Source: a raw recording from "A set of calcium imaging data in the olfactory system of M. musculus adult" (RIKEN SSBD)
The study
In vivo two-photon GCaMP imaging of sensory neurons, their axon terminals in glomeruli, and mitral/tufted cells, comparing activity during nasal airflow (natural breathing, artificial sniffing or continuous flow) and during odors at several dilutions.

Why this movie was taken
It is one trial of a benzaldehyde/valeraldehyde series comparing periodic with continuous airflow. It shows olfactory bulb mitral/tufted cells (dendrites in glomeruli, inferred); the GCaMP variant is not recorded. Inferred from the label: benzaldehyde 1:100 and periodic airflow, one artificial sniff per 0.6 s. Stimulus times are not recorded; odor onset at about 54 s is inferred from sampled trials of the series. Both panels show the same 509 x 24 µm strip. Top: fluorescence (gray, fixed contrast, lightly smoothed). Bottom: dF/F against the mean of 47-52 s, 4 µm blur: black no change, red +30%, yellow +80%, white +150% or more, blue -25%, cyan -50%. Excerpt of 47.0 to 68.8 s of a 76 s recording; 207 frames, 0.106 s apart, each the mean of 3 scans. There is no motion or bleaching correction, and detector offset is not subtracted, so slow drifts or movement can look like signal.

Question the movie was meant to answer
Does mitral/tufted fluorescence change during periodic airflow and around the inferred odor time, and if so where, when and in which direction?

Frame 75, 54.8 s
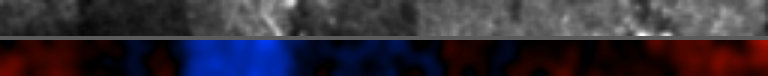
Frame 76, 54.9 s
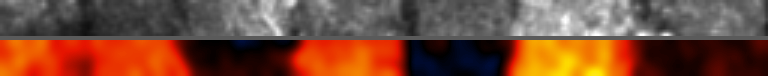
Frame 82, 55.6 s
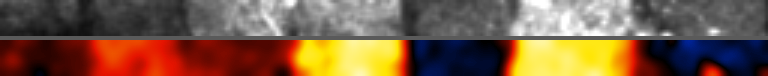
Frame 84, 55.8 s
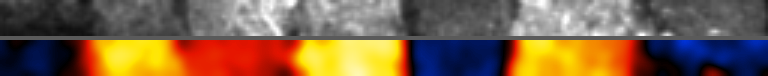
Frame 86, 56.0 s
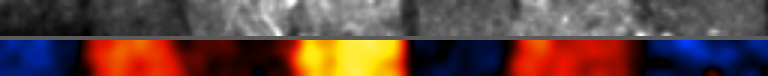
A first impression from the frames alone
Odor moves one glomerulus earlier in the sniff, then its late phase returns. Notes from the full frame series: under airflow alone this patch peaks about 0.15-0.2 s after the oblique-process patch. During odor it precedes it, and by about 65 s it lags by about 0.2 s again. The oblique-process patch barely shifts. Known: stronger odor shortens mitral latency [PMC6306510]. Inference: the same cells may mark airflow late and odor early, so phase could tell odor from airflow within one glomerulus. Pulsed odor timing and 0.106 s sampling limit the precision.

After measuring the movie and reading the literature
Odor flips one glomerulus from late to early
One glomerulus in a mouse's smell center brightens late in each puff of plain air but early in each puff carrying benzaldehyde; the timing change was seen in one trial and fits a fast odor response covering a weak airflow rhythm, a kind of timing advance already known.

First, the limits. The late-to-early switch is seen in one glomerulus in one trial; no second benzaldehyde-periodic trial, dilution series, steady odor, or sniff or valve record was available.

Under plain periodic airflow the glomerular patch next to the far end (P6) brightens weakly, by about 5%, and late: 164±9 ms after the oblique-process patch (P3). Two further periodic trials of the field give +164 and +155 ms. During benzaldehyde the order reverses: P6 leads P3 by 77±7 ms, in 8 of 8 sniffs. Phase is uniform within the patch and steps at its borders. Unclipped pixels give the same lag, and simulated averaging of scans adds no bias.

Two details of the original note are wrong. Near 65 s the lag is about 285 ms, falling to 251 ms by the end: late again, but not recovered. And P3 itself slips 47-71 ms later during odor against the extrapolated sniff clock, making up to a third of the apparent shift.

What moves P6? With continuous airflow, pre-odor rhythm is at or near noise, yet benzaldehyde arrives in pulses at about 1.66 Hz and P6 again leads P3, in 2 of 2 trials (-33, -35 ms). At odor onset P6 rises before P2, P3 and P4 in 3 of 3 benzaldehyde trials, though after P1. Valeraldehyde, which scarcely drives P6, leaves it late in 2 of 2. The simplest reading is a strong, fast benzaldehyde response covering a weak airflow rhythm, not one response being re-timed.

Some measurements do not fit neatly. The lead is larger with periodic airflow than simple addition predicts, and it drifts in opposite directions under the two airflow modes. P6's airflow trough coincides with P7's airflow peak, so 'late' airflow excitation could equally be early inhibition, and the shift a change of sign. Valve timing could explain the extra lead.

Seen: in this trial, airflow and benzaldehyde put this glomerulus at different phases. Untested: mechanism, cell type, and whether the brain uses it. Nor is the idea new. Putative mitral cells advance from a late baseline phase during excitatory odor while tufted cells barely move (PMC7378796). The probable source, Iwata et al. 2017, names mechanosensory-based phase coding of odor identity in its title, though it could not be opened.

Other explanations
1. Sign change (about 40% that it describes the airflow part; compatible with the main explanation). P6's airflow trough, about -135 ms, coincides with P7's airflow peak (-125), so 'late excitation' may be early inhibition that odor turns into excitation. For: near half-cycle shift; after odor P6 falls below baseline (31.1 to 24.5) while its rhythm grows from 1.0 to 2.7. Against: no inhibition was measured; a sinusoid cannot separate the two. The needed test, the first sniff after airflow starts, lies outside the excerpt.
2. Re-timing of one mechanosensory response (about 15%). For: larger lead with periodic airflow. Against: early odor response in 2 of 2 trials without clear airflow rhythm.
3. Odor pulse timing differs from the sniff (cannot be excluded; no valve record). Pulse timing may set absolute phase and the extra lead; a common offset alone would not spread P6 early and P4 late in one trial. P4's place is weak evidence, since it lies up to 283 ms from P6, close to half a cycle.
4. Movement, bleed-through, clipping, averaging or aliasing (under 5%): checks.
5. Reference shift: P3 contributes 47-71 of about 240 ms.

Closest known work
Nearest opened: PMC7378796. In anesthetized mice putative mitral cells advance firing during excitatory odors (peak 206.7 against 268.6 ms before odor), more for stronger responses; putative tufted cells stay near baseline timing (160 against 150 ms). Same: late sniff phase becomes early with odor in one unit, little in others. Differs: patch recording, natural sniffs, about 60 ms advance, no continuous airflow. Left as new: only one glomerulus with a larger shift, and the continuous-airflow comparison, which the probable source may already contain.

Iwata et al. 2017 Neuron (not open, not read): title states mechanosensory-based phase coding of odor identity.

PMC6306510 (passages opened): stronger odor shortens M/T latency. Compares concentrations or sniff speeds, not air with odor.

PMC13116878 (passages opened): cites airflow-evoked sensory axon responses in about half of glomeruli. No odor phase.

PMC3027679 (passages opened): nasal flow alters bulb activity and odor responses in rats; rate and field potentials.

PMC8691435 (abstract only): honey bee air and odor glomerular codes superpose.

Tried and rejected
Tissue movement and repeated frames. Clipping: unclipped pixels give the same lags. Averaging of 3 scans: simulation shows no bias. Bleed-through: phase steps sharply at borders. Sinusoid-fit artefact: peak picking agrees, and finds no coherent pre-odor phase in continuous air (R=0.38, 0.09). Any-odor effect: valeraldehyde leaves P6 late. Simple addition as full cause of the larger periodic lead: predicts too little. Claim that P6 is the first patch to respond: rejected, P1 is earlier in 3 of 3.

